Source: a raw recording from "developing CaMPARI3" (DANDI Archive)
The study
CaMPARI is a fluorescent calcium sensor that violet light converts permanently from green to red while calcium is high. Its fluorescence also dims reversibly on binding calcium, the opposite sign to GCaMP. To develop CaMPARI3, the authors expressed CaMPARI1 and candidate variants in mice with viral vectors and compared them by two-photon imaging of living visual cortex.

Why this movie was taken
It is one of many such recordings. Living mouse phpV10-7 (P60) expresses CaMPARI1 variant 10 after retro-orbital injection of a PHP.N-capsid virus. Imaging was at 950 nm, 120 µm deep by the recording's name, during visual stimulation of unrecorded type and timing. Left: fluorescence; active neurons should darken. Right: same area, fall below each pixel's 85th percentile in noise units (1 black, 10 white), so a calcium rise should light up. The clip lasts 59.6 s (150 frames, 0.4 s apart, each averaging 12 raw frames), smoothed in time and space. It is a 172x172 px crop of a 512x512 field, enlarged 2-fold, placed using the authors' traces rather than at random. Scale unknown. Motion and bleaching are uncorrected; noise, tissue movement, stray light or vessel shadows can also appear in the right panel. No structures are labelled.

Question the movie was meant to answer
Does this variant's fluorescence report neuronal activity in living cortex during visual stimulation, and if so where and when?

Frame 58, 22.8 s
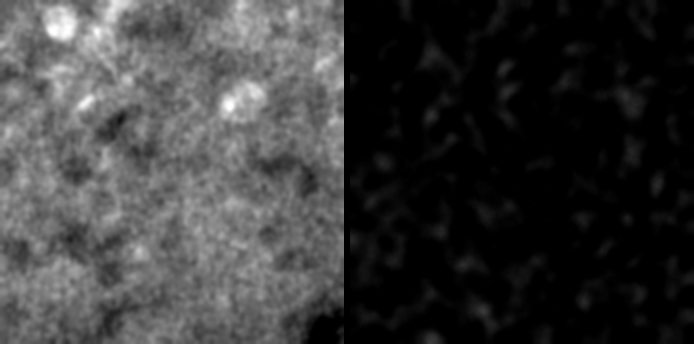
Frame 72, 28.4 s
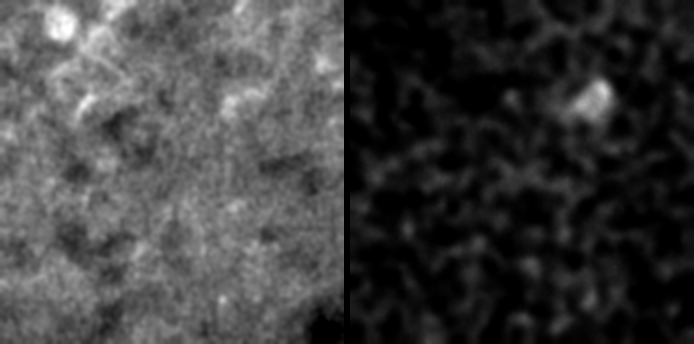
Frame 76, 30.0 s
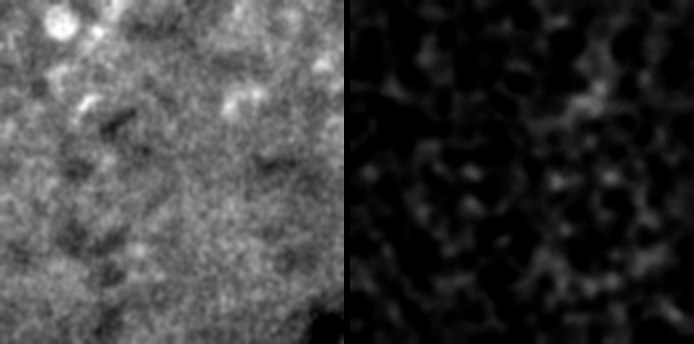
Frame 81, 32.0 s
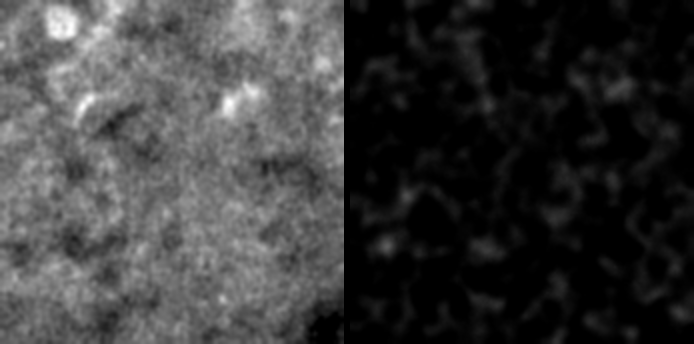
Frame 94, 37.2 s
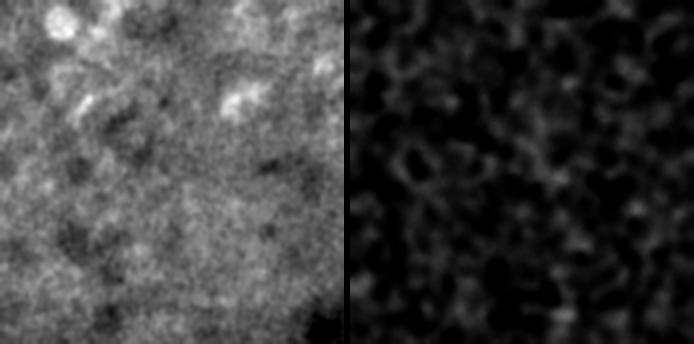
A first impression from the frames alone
Residual fall becomes a streak longer than the soma, possibly a dendrite clearing calcium later. At 28.4 and 28.8 s the strong somatic fall has a weaker shoulder pointing toward the centre of the field. At 30.0 and 30.4 s, when the soma has largely brightened, what remains is an oblique streak running through the soma and past it, on the shoulder's side and faintly on the opposite side. The notes mention only a streak over the cell. A proximal process filling with calcium and recovering later than the soma would give this sequence and would be hard to explain by noise. Rivals are the edge of a soma returning to focus obliquely and chance fusion with the field-wide mesh, which is strong at that time.

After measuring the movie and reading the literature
Streak after neuron's dimming is probably noise
One neuron in living mouse cortex dimmed for about two seconds, as expected for a calcium rise, but the faint streak that seemed to stick out of it as it recovered was not clearly stronger than chance and did not repeat in five other movies, so it is not evidence for a dendrite clearing calcium late.

Two tests that the claim needs could not be run: tracing a labelled process in a z-stack, and timing unsmoothed fluorescence along it. A third, a fall along the streak while the soma is active, came out against it.

The neuron does what a CaMPARI-expressing cell should do when calcium rises. It dims by 8.3% near 28.8 s, has about a third of that left by 30.4 s, and recovers within a few seconds. The tissue is laterally still to about 0.1 raw pixel.

The oblique residue at 30.0-30.4 s is visible, but weak beyond the cell. The limbs fall 9.5 and 7.2 units, against a spread of about 4.5 for the same shapes elsewhere. Those places were chosen because they looked bright. Once quiet frames may also choose their best direction, the best spoke has p 0.13 and the best opposed pair p 0.048; longer windows give 0.07-0.12 and 0.09-0.34. So the evidence is borderline. Pasting a fading soma with no process onto quiet frames gives as much outside area in 19-24% of trials and as long a streak in 3-8%. The limbs point along different angles, and neighbouring frames share noise (0.78).

At the somatic peak neither limb falls. With the place fixed, a 4% fall would be found in 83% of placements, but a direction search finds it in only 14 of 41, so a faint process can hide. The lower-left direction is 2nd brightest of 36, which favours a process, yet its ridge strength is ordinary (72nd percentile). The early shoulder is 1.5-1.8 SD and elsewhere.

None of 5 other movies shows a recovery streak by either test. Nearest opened paper, PMC6974354, finds slower decay in soma than dendrites, the opposite order, with another sensor. Nothing is established as new. The record does not mention the event, and no CaMPARI3 paper was found.

My judgement (inference): a real somatic transient joined by chance to mottle. The mottle follows whole-field brightness closely (r = -0.97) and is about twice its median extent in these frames. Averaging, smoothing and thresholding can make such strands from noise, and the clip was selected for its dip. This covers one event in one cell; the cause of the whole-field dimming is untested.

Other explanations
(1) A proximal process of this cell filling with the soma and clearing later, about 5%. For: the lower-left direction is 2nd brightest of 36. Against: its local brightness excess is only at the 65th percentile, and ridge strength at the 72nd, of the same shape elsewhere. The upper-right limb is no brighter than usual (ridge 6th percentile; its local excess is biased low by the nearby soma). There is no fall at the somatic peak (bound about 2.0% at the lower-left). With the place fixed, a 4% fall is detected in 83% of placements; with direction searched, only 14 of 41, a 6% fall in 38 of 41 and a 2% fall in 2 of 41. A faint process is therefore not excluded. Published dendrites decay faster than somata.
(2) A separate, delayed event in crossing neuropil, about 6%. For: lower-left stays near 11 units through frame 78 and 9.3 in frame 79; its frame 76-77 level occurs in 4 of 130 quiet frames (upper-right: 7 of 130). Against: p 0.07-0.13 once direction is searched.
(3) Soma refocusing, about 4%. Against: lateral shift at most about 0.1 px. Axial movement is untestable without a z-stack.

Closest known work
Nearest opened: PMC6974354 (passages read): GCaMP6s imaging of soma, trunk and tuft in mouse V1 layer 5. Same: compares somatic and dendritic calcium in vivo. Differs: another sensor, resolved dendrites, and slower rise and decay in the soma, opposite to this claim. What is left as new: nothing established.
PMC6664352 (passages read): review; somatic decay expected longer than the proximal apical dendrite, about 150%.
PMC6202339 (passages read): CaMPARI2 v CaMPARI1; says CaMPARI1 unbinds calcium slowly, and images CaMPARI2 in mouse visual cortex. No late dendritic residue in the passages read.
PMC9871923 (passages read): CaMPARI1 v CaMPARI2 in V1 by two-photon red-to-green ratio of somata; no dendritic time course in the passages read.
PMC7982875 (not opened, abstract only): TubuTag, a photoconvertible sensor for dendritic calcium; a different sensor.

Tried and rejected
Straight-line angle scan: the limbs share no single axis. Fixed limbs gave z of about 2, weakened once direction search was counted. Longer windows did not strengthen the pair. The peak-time excess in rec_15978716 was cell edge. Could not be run: tracing in a z-stack, and unsmoothed raw fluorescence; only smoothed 8-bit renderings were available.

